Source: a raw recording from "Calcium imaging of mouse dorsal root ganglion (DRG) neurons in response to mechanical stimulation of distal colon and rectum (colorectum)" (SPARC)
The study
The authors image mouse dorsal root ganglia (DRG) ex vivo, still connected to the distal colon and rectum (colorectum), to characterize how colorectal sensory neurons respond to mechanical and chemical stimuli and where these neurons lie.

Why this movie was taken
It is one of many recordings made to survey ganglia, here the L6 DRG of a female mouse, 18.2 weeks, saline group. The file name suggests graded colorectal distension (probably steps from 15 to 60 mmHg); onset times are not recorded. VGLUT2 sensory neurons express GCaMP6f (brighter when calcium rises). Only a small share of a ganglion's neurons serve the colon. Top panel: widefield fluorescence as deposited, reduced in size. Bottom panel: the same field, aligned, showing each spot's rise over its baseline relative to its surroundings (black none, white 5%), lightly smoothed in space and time. It hides changes shared by the whole field; focus shifts, movement or drifting debris can light it up, and rings or crescents when tissue shifts are probably dust on the optics. 175 frames, about 35 s (timed from this mouse's other recordings); one frame in 12 was kept, so brief events can be missed. Scale not recorded. Nobody chose the recording for what it shows; it may be uneventful.

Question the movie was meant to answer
Do any neurons in this ganglion change their calcium signal during the recording, and if so which, when and for how long?

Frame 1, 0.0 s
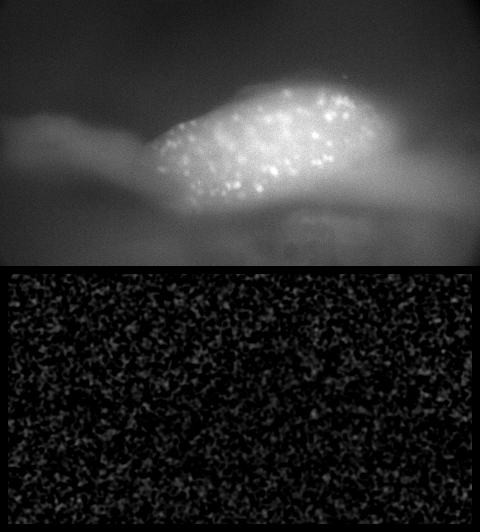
This L6 dorsal root ganglion houses the cell bodies of sensory neurons, and the paler trunks leaving its two ends carry their axons toward the spinal cord and the periphery. Each neuron is pseudounipolar: one branch reaches a target such as the colorectal wall, the other the cord. From other work, L6 colorectal afferents run mainly in the pelvic nerve. When the gut wall is stretched, their endings depolarize and fire. Spikes travelling past the ganglion can invade the soma and open voltage-gated calcium channels, and GCaMP6f then brightens within a fraction of a second and fades more slowly as calcium is cleared. Distension, if applied here, should therefore pick out a few scattered somata, with stronger stretch probably recruiting more of them.

At the start the ganglion appears quiet. Dozens of somata already stand out, especially near its margins, over a haze from deeper, out-of-focus cells. That steady brightness probably reflects differences in GCaMP6f expression, depth and resting calcium, and a single frame cannot make it evidence of firing. The rise-over-baseline map shows only faint speckle, equally present outside the ganglion, so no neuron shows a calcium rise distinguishable from noise yet.

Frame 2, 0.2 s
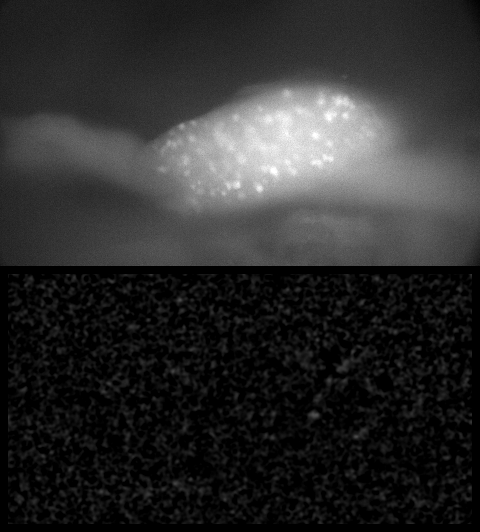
The ganglion still gives no convincing sign of firing. A fifth of a second is long enough for GCaMP6f to begin reporting a burst of spikes, yet the bright somata look the same as before and most of the rise map remains speckle, somewhat weaker than at the start.

The only hints are faint patches toward one end of the ganglion. One lies among the crowded bright somata near the upper margin, and a small spot lies between bright cells farther in, where the first frame already had a weak speck. Both are far below the 5% ceiling. A neuron starting to load calcium could look like this, but so could a slight tissue or focus shift, which changes the signal most beside bright cells. The patchy, streaked arrangement makes movement the likelier guess for the marginal group. The inner spot would count as a response only if it grew into a soma-sized rise and then decayed.

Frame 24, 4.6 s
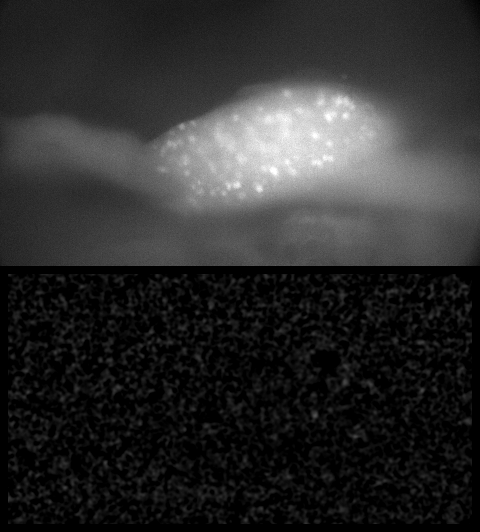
No neuron has yet given a convincing calcium response; the one conspicuous event of this interval looks more like a small shift of tissue. Near the end of the ganglion where the earlier hints lay, a compact spot emerged at about 2.4 s, strengthened to 3.8 s and was gone by 4.6 s. A firing soma usually does the reverse: GCaMP6f rises quickly, then fades more slowly as pumps and mitochondria clear calcium. The spot also had a dark crescent against it, as expected from displacement, and a second spot rose and vanished with it over a speck just outside the ganglion's margin, where no soma is visible. A brief burst in one neuron is not excluded, but movement, perhaps from bath flow or a tug through the attached nerve, is likelier.

The inner spot noted earlier stays faint without growing into a response, which weakens the case for a neuron loading calcium there. The other somata look unchanged.

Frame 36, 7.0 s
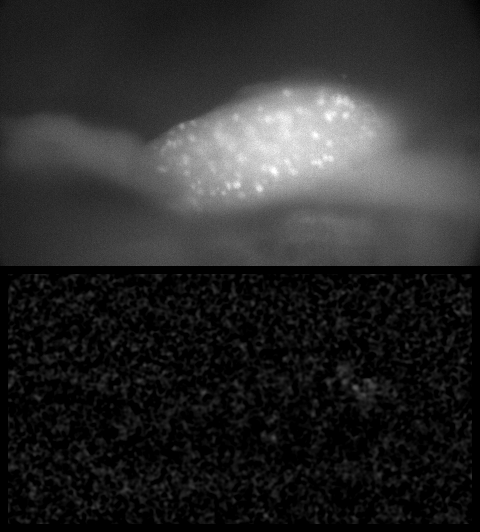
A few somata near the upper margin may be starting to fire weakly, but a fall in light over the whole field now confuses the reading. At about 6.2 to 6.4 s one small spot beside the crowded bright cells rises by 2 to 3%, about what one spike can add to GCaMP6f in this kind of preparation (PMC6513768). Before this, its region lay darker than baseline, and that darkness lifts as the spot brightens, as expected of cells leaving a silent state. In two other distension recordings of this ganglion the same spot brightens near 6 s too, so a first, low-pressure step is a reasonable guess.

A broad rise near that end of the ganglion also begins at 6.2 s, too diffuse for one soma, and a compact point appears inside it at 7.0 s, perhaps a separate neuron. By 7.0 s, however, ganglion, nerve trunk and background are all dimming, so the wide patch is probably uneven illumination or slight movement rather than many neurons loading calcium. The inner spot seen earlier keeps fading slowly. A small speck over a bright lower-margin soma appears with the dimming and is not a secure response.

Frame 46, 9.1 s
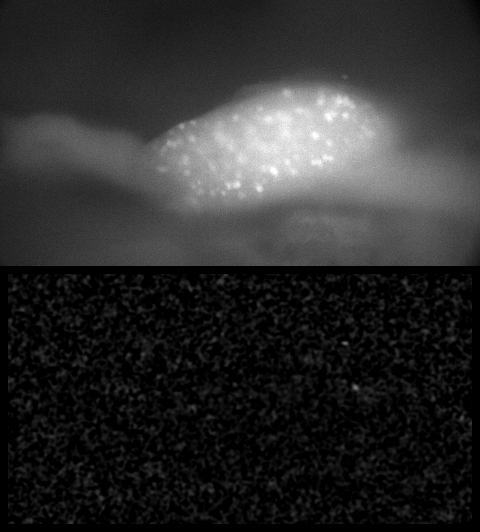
Most of the broad change in this interval is a fall in light, while one or two small neurons probably fire briefly. From 7.0 to about 8.8 s the ganglion dims by about 4%, the nerve trunk and empty background by more, and tissue position changes very little. A weaker lamp or something crossing the light path would do this, since neuronal calcium could not darken background. The broad rise at the ganglion's end, peaking with the dimming, and the bands over ganglion and trunk follow from the uneven loss. The lower-margin speck keeps the same timing, so it is not a response.

Two compact points stand out at 9.1 s. The one among dim somata rises within about 0.2 s near 8.7 s, at the same place as at 7.0 s, and gains 2 to 3%. That suits one or a few spikes in one neuron. The other lies over the speck outside the margin, which has flickered since the start, so its overlap may be chance. A spot beside the crowded marginal somata also shows weak rises of about 2% near 7.4 and 8.4 s, probably sparse firing.

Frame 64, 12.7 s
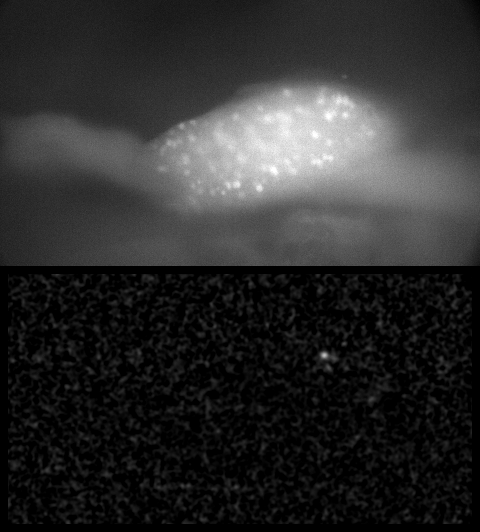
A small group of neurons at the upper margin probably begins to fire together near the end of this interval. By 11.9 s faint rises appear beside the crowded bright somata, and by 12.7 s one is strong, round and soma-sized, up about 6% over its surroundings, with two weaker ones beside it at 2 to 3%. All three climb over roughly a second and hold, as somata loading calcium during a spike train would. They stay after movement and focus change are allowed for. The dark patch here at 10.3 s was not something crossing the tissue: it covers these same spots, below their own baseline while silent.

The whole ganglion also shifts slightly from about 11.3 s. A pressure step could both pull the attached nerve and excite colorectal endings, and two other distension recordings of this ganglion show the main spot rising at nearly the same time. The cause is therefore probably distension, though no pressure trace proves it. The point seen at 9.1 s faded by 9.7 s, which fits the calcium tail of a brief burst. The speck outside the margin flashed alone at 10.9 s, so it need not share a cause with that cell.

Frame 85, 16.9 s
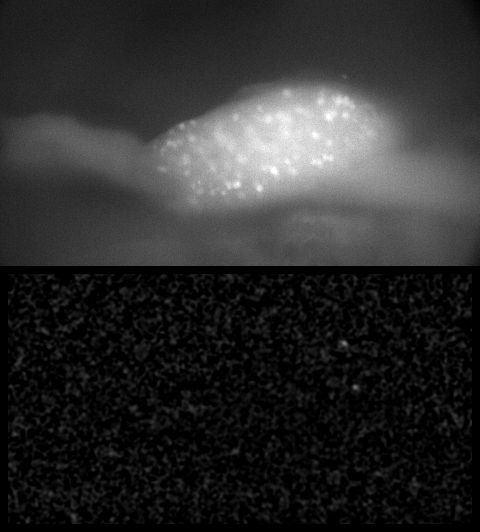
The marginal group has probably just completed a bout of firing of about five seconds and is clearing calcium. The strongest spot held from 12.7 to 16.1 s, averaging 6 to 7% over its surroundings, while the two beside it held at about 3 to 4%. All then fell smoothly over about a second and were almost gone by 16.9 s. GCaMP6f in DRG somata usually returns to baseline in 1 to 2 s (PMC6513768), so neurons that stop firing together can fade together. Each rise is round, has no dark partner on its other side, and is not removed by allowing for movement. Distension steps in this laboratory's earlier protocol lasted 5 s (PMC6513768), and two other distension recordings of this ganglion show the main spot active over nearly the same interval, so a pressure step is the likely cause.

The compact spot among dim somata is at the place seen at 9.1 s. It flashed near 13.1 and 15.3 s and again from 16.9 s, which fits brief bursts in one neuron. The speck outside the margin brightens as well, but it flickers throughout, and other somata show no convincing change.

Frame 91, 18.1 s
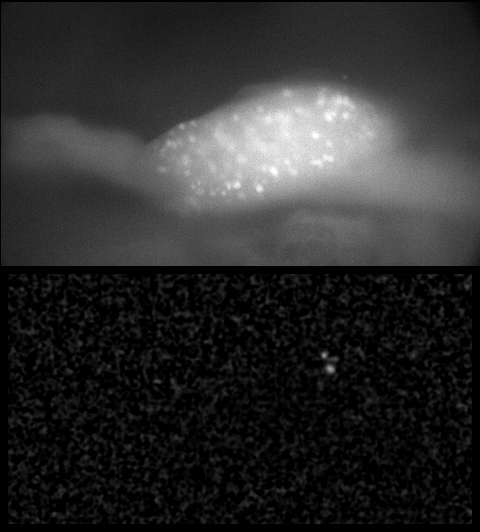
The marginal group of neurons is starting a new bout of firing after about a second of rest. From 17.9 s patches appear where the earlier cluster lay, and by 18.1 s they have sharpened into two round spots and a weaker third. A rise this fast, in the same three places, suits voltage-gated calcium entry during renewed spike trains. The tissue is displaced again at 17.7 to 17.9 s, visible as a wider blank edge left by alignment of the recording. A new pressure step could cause both the tug and the firing, and two other distension recordings of this ganglion have a rise of the upper spot at about 18 s as well. Movement alone is less likely, because the rises remain soma-shaped once it is allowed for.

The lone spot among dim somata behaves like a separate neuron: it rose within about 0.2 s at 16.9 s, gained about 3% and faded over roughly a second, the shape expected of a brief burst. The speck outside the margin faded over the same time, but this structure has flickered on its own before, so a shared ending is weak evidence against the neuron.

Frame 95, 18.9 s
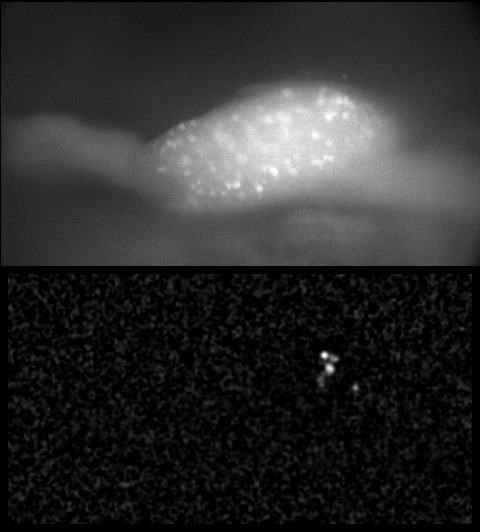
The group near the upper margin is now firing more strongly than in its first bout, so the neurons probably encode a stronger stimulus. The upper spot nears the map's 5% ceiling by 18.9 s, the lower is close behind, the third also climbs, and a faint fourth emerges below from 18.3 s. In the original image the upper and lower somata are already up by about 7 to 9% over their surroundings, against about 6 and 4% in the earlier bout. The lower one has gained most. Distension steps that rise in pressure would recruit stretch-sensitive afferents in this graded way; without a pressure trace that remains an inference, but it fits better than a tilt or focus change, which does not reproduce these round rises.

A separate compact spot nearer that end of the ganglion appears at 18.5 s, is clear at 18.7 s and has stopped growing by 18.9 s. It is the same place that brightened briefly at 9.1 and 17.1 s, so one neuron probably fires single spikes or short bursts there. Other somata show no convincing change.

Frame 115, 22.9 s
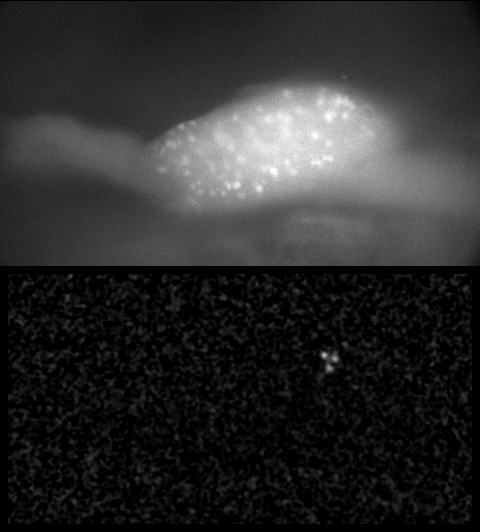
The neurons near the upper margin keep firing for about five seconds and then begin to quieten. Their three main spots stay in place from 18.9 to 22.3 s and are weaker but still present at 22.9 s. They do not change in step: the upper spot is strongest until about 20 s and then dims, the lower peaks again near 21 s and falls by 22.3 s, and the third is steady until about 22.5 s. Separate neurons, each adapting and clearing calcium at its own pace, would produce this. The tissue, held displaced since 17.9 s, springs partly back at about 22.6 s, just as the main decline starts. The end of a pressure step would explain both.

The lone spot flashes at 18.7, 20.5 and 22.1 s, each time rising in 0.2 to 0.4 s to about 4% and fading over about a second. This quick rise and slower fall is typical of GCaMP6f, so one neuron probably fires single spikes or short bursts roughly every 1.6 s, independently of the sustained group. Other somata show no convincing response.

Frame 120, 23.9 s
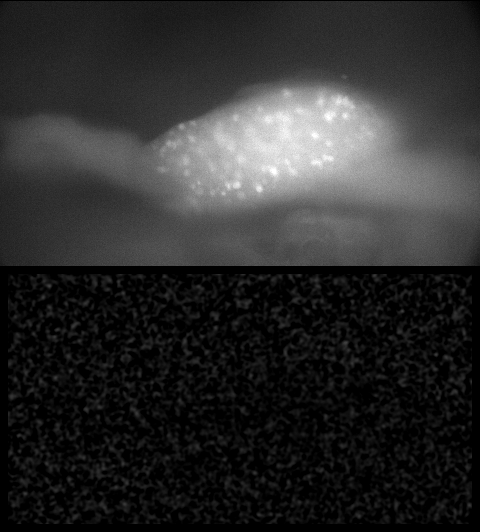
The marginal neurons stop firing together and clear their calcium, ending a bout of about 5.5 s. From 22.9 s the three spots weaken nearly in step, are faint traces at 23.5 s and are close to background speckle by 23.9 s. The fall began as the displaced tissue sprang back at about 22.6 s, and takes roughly a second, within the 1 to 2 s that GCaMP6f usually needs in DRG somata (PMC6513768). Neurons released from one stimulus would fade together in this way. A small tail of 1 to 2% over the surroundings remains at the three spots at 23.7 to 24.1 s, which suits calcium not yet fully cleared.

The lone spot also falls silent. The speck outside the margin brightens at 23.1 to 23.3 s and dims later, but it has flickered throughout and does not decide what these somata are doing. By 23.9 s no soma shows a clear rise on the map.

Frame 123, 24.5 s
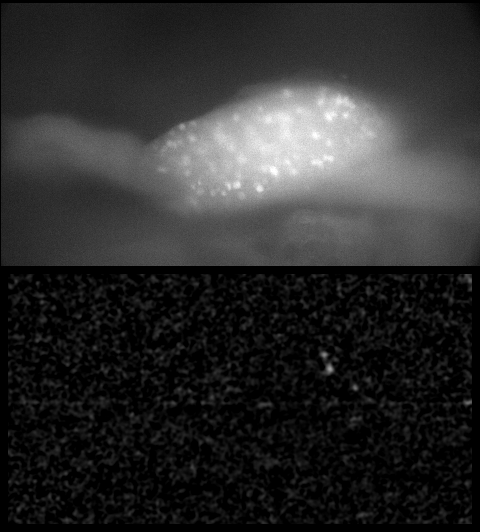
The marginal neurons start a third bout of firing. At 24.1 s the region is near noise level and at 24.3 s it shows only a faint trace; by 24.5 s two compact spots stand out where the earlier cluster lay, and the lone spot nearer that end of the ganglion brightens with them. Such a rise within about 0.4 s suits spike trains loading calcium, and the shared start suits one stimulus reaching several endings.

The recording's alignment leaves wider blank strips along the picture's edges from 24.3 s, so the ganglion has just been displaced further than in the two earlier bouts, when narrower strips appeared. A stronger distension would pull the attached nerve more and drive the afferents again, and two other distension recordings of this ganglion show the same displacement and a rise of the upper spot at nearly this time. Imperfect alignment alone is unlikely, since the bright somata elsewhere leave no such spots. Other somata show no convincing change.

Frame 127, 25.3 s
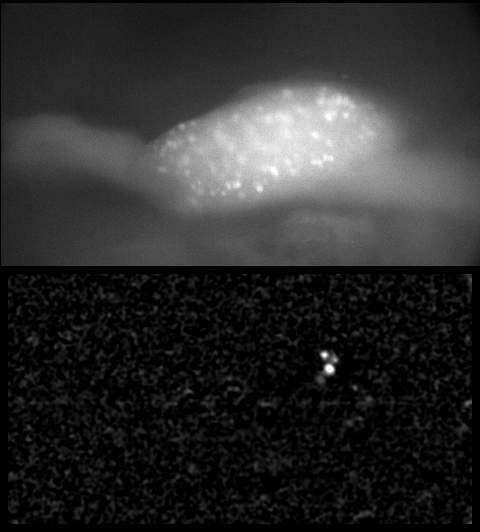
The marginal neurons are very probably firing again, and harder than before. The lower spot climbs from 24.5 s, reaches the map's 5% ceiling by about 24.9 s and stays there; the upper spot nears the ceiling, the third strengthens more slowly, and a faint fourth emerges below. Fast brightening that then holds suits repeated spikes loading calcium faster than the somata clear it. In the original image the lower soma is up by about 10% over its surroundings, against about 7% in the last bout and 4% in the first, while the upper soma has gained less. Afferents with different thresholds and gains would respond this way to rising distension pressure, which is the likely but unrecorded cause.

The lone spot instead peaks at 24.7 s and fades over about a second while the cluster holds, as a separate neuron firing briefly would. Bright somata along the lower margin stay at noise level although the whole ganglion has shifted, which speaks against imperfect alignment as the source.

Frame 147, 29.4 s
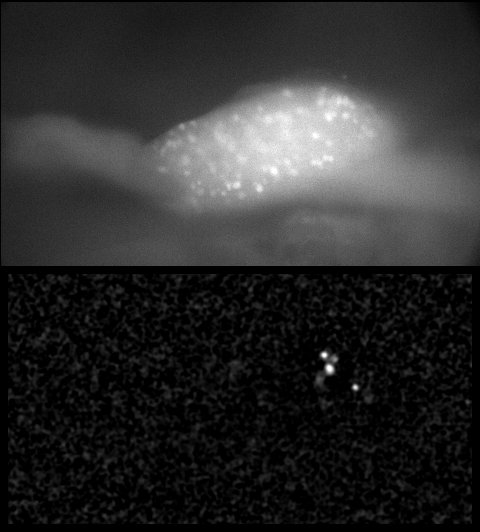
The marginal neurons keep firing and hold their calcium up for about five seconds since 24.5 s. The lower and upper spots stay near the map's ceiling, in the same places and still soma-sized, while the third peaks near 26.4 s and then settles lower. Such a plateau suits spikes that keep replacing the calcium being cleared. The fourth patch stays broad and dim, perhaps a deeper, blurred cell or scattered light from its neighbours.

The lone spot keeps its own rhythm but no longer returns to baseline between events: it peaks at 27.4 s, falls to a little under half by 28.0 s, peaks again at 28.8 s and is bright at 29.4 s. A neuron firing bursts close enough for calcium to add up would do this. The speck outside the margin stays unlit and lower-margin somata stay at noise level, which weakens shared movement. The extra displacement present since 24.3 s relaxes at about 29.2 s, after five seconds, the length of a distension step in this laboratory's earlier protocol (PMC6513768). Distension is therefore the likely drive, without a pressure record to prove it.

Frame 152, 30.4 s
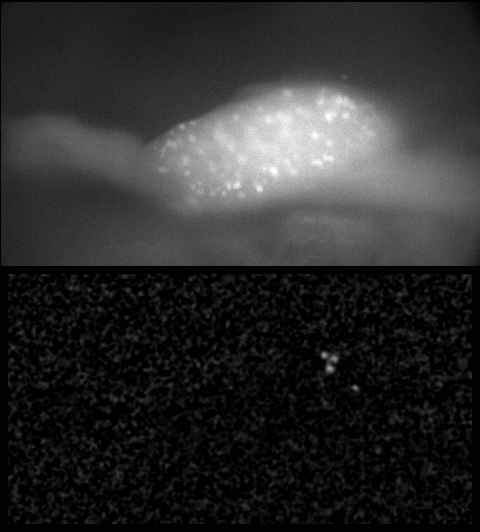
The active group near the upper margin is now probably firing less and clearing calcium. From 29.4 s the upper and lower spots fall steadily from near the map's ceiling to roughly half by 30.4 s, keeping their places and shapes. Pumps and exchangers removing calcium once spikes slow would give this graded fall. It begins just after the tissue relaxed from its displaced position at about 29.2 s, as the release of a distension would explain. The third spot hardly dims and now nearly matches the other two, so its neuron may still be firing or may clear calcium more slowly. The fourth, broad patch is lost in noise by about 30.0 s.

The lone spot nearer that end also dims smoothly over the same second, without another flash, so its drive probably weakened at the same time. The unequal fading and the unlit speck outside the margin favour firing neurons over a return of focus. Other somata remain at noise level.

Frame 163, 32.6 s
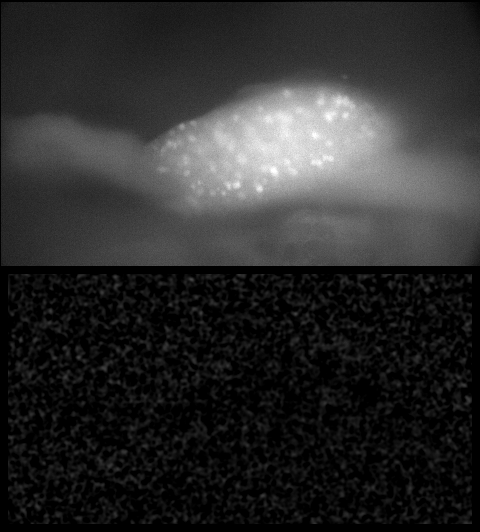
The small group of neurons near the upper margin has returned close to baseline, because their firing most likely stopped and pumps and exchangers cleared the remaining calcium. The lone spot is weak at 30.8 s and lost by about 31.4 s. The upper and lower spots fade over the same time, while the third is the brightest of the group at 30.8 to 31.2 s, faint at 31.4 s and only a trace at 31.8 s. By 32.2 s none stands out.

The decline since 29.4 s thus took about two seconds and was staggered, which suits separate somata clearing calcium at different rates and is little changed when movement and focus are allowed for. The third also outlasted the others around 22.9 s, so it may be a slower-clearing cell or one that fires on briefly after the stimulus. A thin streak beside the marginal somata at 31.2 to 31.4 s hints at slight tissue movement, but it is unlike the round spots. Other somata stay at noise level.

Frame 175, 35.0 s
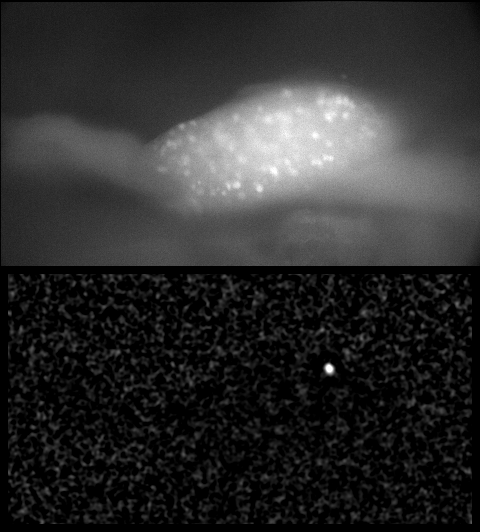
A single neuron among the crowded somata near the upper margin is firing again, this time alone. Nothing clear stands out at 33.0 s. A soma-sized spot appears there by 33.4 s, reaches the map's 5% ceiling at about 34 s and stays there to 35.0 s, still round and in place. It is the lower spot of the earlier group, at the same position to within a fraction of its width, and in the original image it is up by about 10% over its surroundings, as in the third bout. Fast loading through voltage-gated calcium channels, sustained by repeated spikes, would produce this. Its neighbours and the speck outside the margin remain at noise level and the tissue does not shift again, so movement is very unlikely.

This burst begins about four seconds after the displacement relaxed, so it does not look like an ordinary response to a pressure step. It may be after-discharge or ongoing activity: in a mucosal-shear recording of this ganglion the same place is bright from the first frame until about 17 s. The recording ends before any decay, so the response lasts at least 1.8 s, and the map's saturation hides the peak there.

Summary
This L6 ganglion holds sensory somata whose axons reach peripheral targets and the cord. Spikes that invade a soma open calcium channels, GCaMP6f brightens, and clearance dims it. Most somata showed no change distinguishable from noise. Four neighbouring spots near the upper margin rose together at about 11.7 to 17, 17.9 to 23.5 and 24.4 to 31.5 s. Each bout was stronger than the last: the lower spot gained about 4, 7 and 10% over its surroundings, the upper 6.5, 8 and 9%, the third 3, 6 and 6%. From 33.2 s the lower spot rose alone to the end.

The rises survive allowance for movement and focus. The ganglion was displaced from about 17.9 to 22.5 and 24.3 to 29.2 s, and two other distension recordings of it show the same displacements. The upper spot in those recordings is active near 6, 12, 18 and 25 s. Four steps of 15, 30, 45 and 60 mmHg, 5 s each, as in this laboratory's earlier protocol (PMC6513768), would explain this. A dip at 7.0 to 8.8 s was a loss of light over the whole field, and the compact spot at 2.4 to 4.2 s had the wrong shape for calcium.

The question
Largely answered. The upper, lower and third spots very probably are responding neurons over the three bouts; the fourth is weak and may be scattered light. The upper one also shows rises of 2 to 3% at 6.4 to 10 s. The lower one fires again from 33.2 s for at least 1.8 s, cut off by the recording's end. A lone spot nearer the ganglion's end is probably a fifth neuron: it flashes for about a second at 7.0, 9.1, 13.1, 15.3, 17.1, 18.7, 20.5, 22.1 and 24.8 s, and fires almost continuously from 26.2 to about 31 s. Weaker rises at 1.4 and 3.2 s are uncertain. The link to distension is likely, but no pressure trace confirms it, and no calcium-independent label rules out every local tissue effect.

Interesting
1. The responses grow from bout to bout, but differently. The upper neuron is already near its maximum in the second bout, whereas the lower one keeps growing. The upper may have a lower threshold, as its weak rises from 6.4 s and its clearer ones near 6 s in the other distension recordings suggest. The growth is fairly secure; thresholds are a guess without pressure. Recording pressure alongside, with steps in random order, would test this.

2. The lower neuron fires alone about four seconds after the last displacement ends. In another distension recording it stays active through gaps between bouts, and in a mucosal-shear recording it starts bright and stops near 17 s. After-discharge or ongoing activity could explain this; confidence in repeated activity is high, in its origin low. A long recording without stimulus, then cutting the pelvic nerve, would separate peripheral from central or local sources.

3. The lone neuron flashes about every 1.6 s between 17 and 22 s, with a fast rise and slower fall. These may be single spikes, which usually give more than 3% in this preparation (PMC6513768). In two other distension recordings the same place brightens only from about 21 s and then stays up. It may have a higher threshold with variable ongoing firing; confidence is moderate. Every original frame and blocking spikes with lidocaine would decide.

